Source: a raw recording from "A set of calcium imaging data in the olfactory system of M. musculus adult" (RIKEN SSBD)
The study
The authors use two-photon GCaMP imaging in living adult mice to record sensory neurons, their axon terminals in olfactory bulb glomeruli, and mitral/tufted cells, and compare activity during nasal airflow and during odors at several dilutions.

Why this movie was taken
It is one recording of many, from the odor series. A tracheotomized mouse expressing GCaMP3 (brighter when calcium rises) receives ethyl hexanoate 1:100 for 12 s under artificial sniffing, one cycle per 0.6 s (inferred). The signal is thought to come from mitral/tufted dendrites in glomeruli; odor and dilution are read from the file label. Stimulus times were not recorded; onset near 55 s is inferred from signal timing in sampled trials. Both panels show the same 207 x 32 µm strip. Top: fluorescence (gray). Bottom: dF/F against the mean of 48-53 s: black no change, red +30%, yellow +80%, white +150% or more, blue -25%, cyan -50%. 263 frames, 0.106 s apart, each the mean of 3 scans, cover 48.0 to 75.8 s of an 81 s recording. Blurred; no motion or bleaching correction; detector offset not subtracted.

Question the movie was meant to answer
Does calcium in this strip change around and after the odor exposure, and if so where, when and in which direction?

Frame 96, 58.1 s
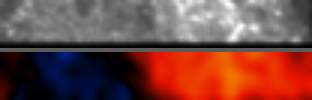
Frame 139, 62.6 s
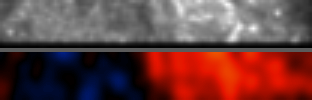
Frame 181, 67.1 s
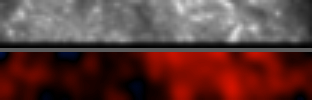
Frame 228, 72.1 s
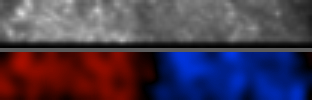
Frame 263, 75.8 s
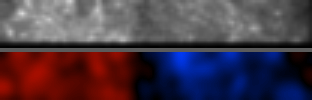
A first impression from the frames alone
Dendrites that stayed quiet during the odor fire a strong OFF response confined to one probable glomerulus. Seen: at about 67.3-67.4 s, when the right half's next pulse was due, the left half's dendrites rose instead. They passed 20% within about 0.3 s, reached about 37% near 68.1 s and decayed over about 2 s, while the right half fell below rest. The notes report the same exchange in three repeat trials. Established: OFF responses in the bulb are known but uncommon. Inference: this is release from inhibition, at the receptor or in the bulb. A rival is recovery of receptor neurons from depolarization block by a strong odor, but block should follow an initial excitation and the left half showed no clear onset transient. A second rival is a pressure or flow transient at valve closure acting on airflow-sensitive receptors.

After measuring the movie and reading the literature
A damped glomerulus lights up when odor ends
In one patch of a mouse's olfactory bulb, the sniff-linked calcium rhythm shrank during a strong fruity odor and calcium signal then rose by 34-40% just after the odor's expected end, in four of four repeats at one site, while the neighbouring patch did the reverse.

Four of four trials at one site show the reader's event. Near 67.1-67.4 s the left half of the strip brightens to a mean of 34-41% while the right half falls below rest. It fills the left tissue and stops at the dark gap. Decay is incomplete when the excerpt ends.

What is missing comes first. There is no blank valve switch, other dilution or duration, valve record or receptor-axon movie, and apparently only one mouse. The claim therefore covers one region under one stimulus, and every mechanism is inference.

Could the processing have made it? Each frame averages three scans, which blurs events below about 0.1 s but leaves six samples per sniff. A fixed baseline cannot create a late, opposite change in two halves. Registering the frames leaves OFF unchanged. The excerpt hides full recovery, the strip hides the glomerulus outline, and an uncorrected offset makes percentages approximate.

The left half was not simply quiet. Before odor it followed the sniff at 2.0-4.0%; during odor this was 0.2-1.7%, with 25 of 25 overlapping windows below the pre-odor minimum in each of four trials, while the neighbour's rhythm grew 2.0-2.6 fold. This favours suppression. Against a complete silence, a small rhythm remained in early odor in three of four trials. The mean fell only 1.1-3.8%, marginally in trial 21. The gap's rhythm fell too in three of four, and the right rhythm was weaker after odor than before, so a change in airflow drive is not excluded.

The OFF rise came 11.9-12.1 s after the neighbour's onset in all four. I judge release from suppression, with overshoot, most likely (about 0.6). Its site is open. Left and right means correlate negatively during odor, -0.68 to -0.89: as the neighbour adapts, the left creeps up in three of four trials. This fits lateral inhibition and corrects my earlier statement, but slow trends can agree by chance, and receptor adaptation would look alike. Elsewhere, suppressed mitral/tufted calcium usually came with reduced glutamate input, which favours a presynaptic origin. Depolarization block lacks an onset transient in four of four, yet residual dilute odor may contribute. A valve transient is unlikely, not excluded.

The nearest opened paper, PMC3578271, found OFF responses in 2% of 91 responding glomerular regions. What remains new is the reduced sniff rhythm before OFF and the repeated exchange with an adjacent region. The likely source paper was not read and may already show this. It is a clean case of a known kind.

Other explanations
1. Falling or residual odor: dilute odor excites this glomerulus, while 1:100 blocks or inhibits it. For: late creep upward, decay over seconds. Against: no excitation at onset in 4 of 4, although concentration then also rises from zero; a fast rise could hide it. No dilution series was available. About 0.2.
2. Valve or airflow transient. For: the left follows airflow before odor, and no blank exists. Against: the right follows it too and falls; nothing appears on the left at onset in 4 of 4; the rise lasts seconds. About 0.12.
3. Lateral inhibition from the right glomerulus, a sub-form of the main explanation. In my first report I said suppression did not clearly weaken as the right adapts. The test says otherwise: in two-sniff bins during odor, left and right means correlate at -0.88, -0.68, -0.89, -0.72. This favours lateral inhibition, but two slow trends can correlate without cause, and receptor adaptation gives the same.
4. Motion, focus, bleaching, decoding: about 0.01. Registration leaves the effect, and the halves change in opposite directions.
5. Other labelled cells: mitral/tufted identity is inferred in the record. This changes the wording only.

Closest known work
Nearest opened: PMC3578271 (passages). Of 91 responding glomerular regions 2% gave OFF responses, and of responding juxtaglomerular cells 3%; the OFF latency of a cell followed odor duration. Same: glomerulus-scale rise at odor end. Left as new here: sniff-resolved reduction of rhythm before OFF, and repeated opposite behaviour of an adjacent region; the passages read do not show either.
PMC4219419 (passages): mitral cells occasionally show OFF, none in almost 1000 external tufted cell-odor pairs; somata.
PMC8059884 (passages): suppressed mitral/tufted calcium nearly always had suppressed glutamate input; 1.8% of pairs under anesthesia, 21% awake. It bears on mechanism; no post-odor overshoot in the passages read.
PMC6597857 (passages): inhalation-linked suppression, rare. PMC6397952 (passages): ON/OFF-like units for concentration steps. PMC7335155 (passages): antagonism and inhibitory responses in receptor neurons; Inagaki et al. 2020 cited there, not read. PMC13116878 (passages): airflow-driven basal activity and inhibited glomeruli. PMC3610170 (passages): apparent OFF from sniff bursts in awake mice; less likely under a fixed artificial sniff, which is itself inferred.

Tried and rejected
Motion as cause of OFF: rejected by registration. Light spread as cause of the left rhythm before odor: rejected as the main source, since right modulation of 14-17% during odor left at most 1.2% on the left in the fitted odor periods. OFF as an enlarged sniff rhythm: not supported; amplitude at 67.8-71.5 s is 2.9-3.1%, like before odor, and above off-frequency noise in only 2 of 4 trials, though in trial 25 the post-odor median was 4.2% against 2.5% before. Sniff pacing of OFF: pulses are evident by eye only in trial 22; not claimed. Gap control: its rhythm also fell in 3 of 4 trials (2.6-2.8 to 1.0-1.4%) and rose in trial 25, so the loss may extend into the gap or reflect mixed light. Right rhythm after odor was also below its pre-odor value (2.4-4.2 against 5.9-6.9%), so the airflow drive may not have been the same after odor. Other dilution: refused. Search on depolarization block: no searches left.

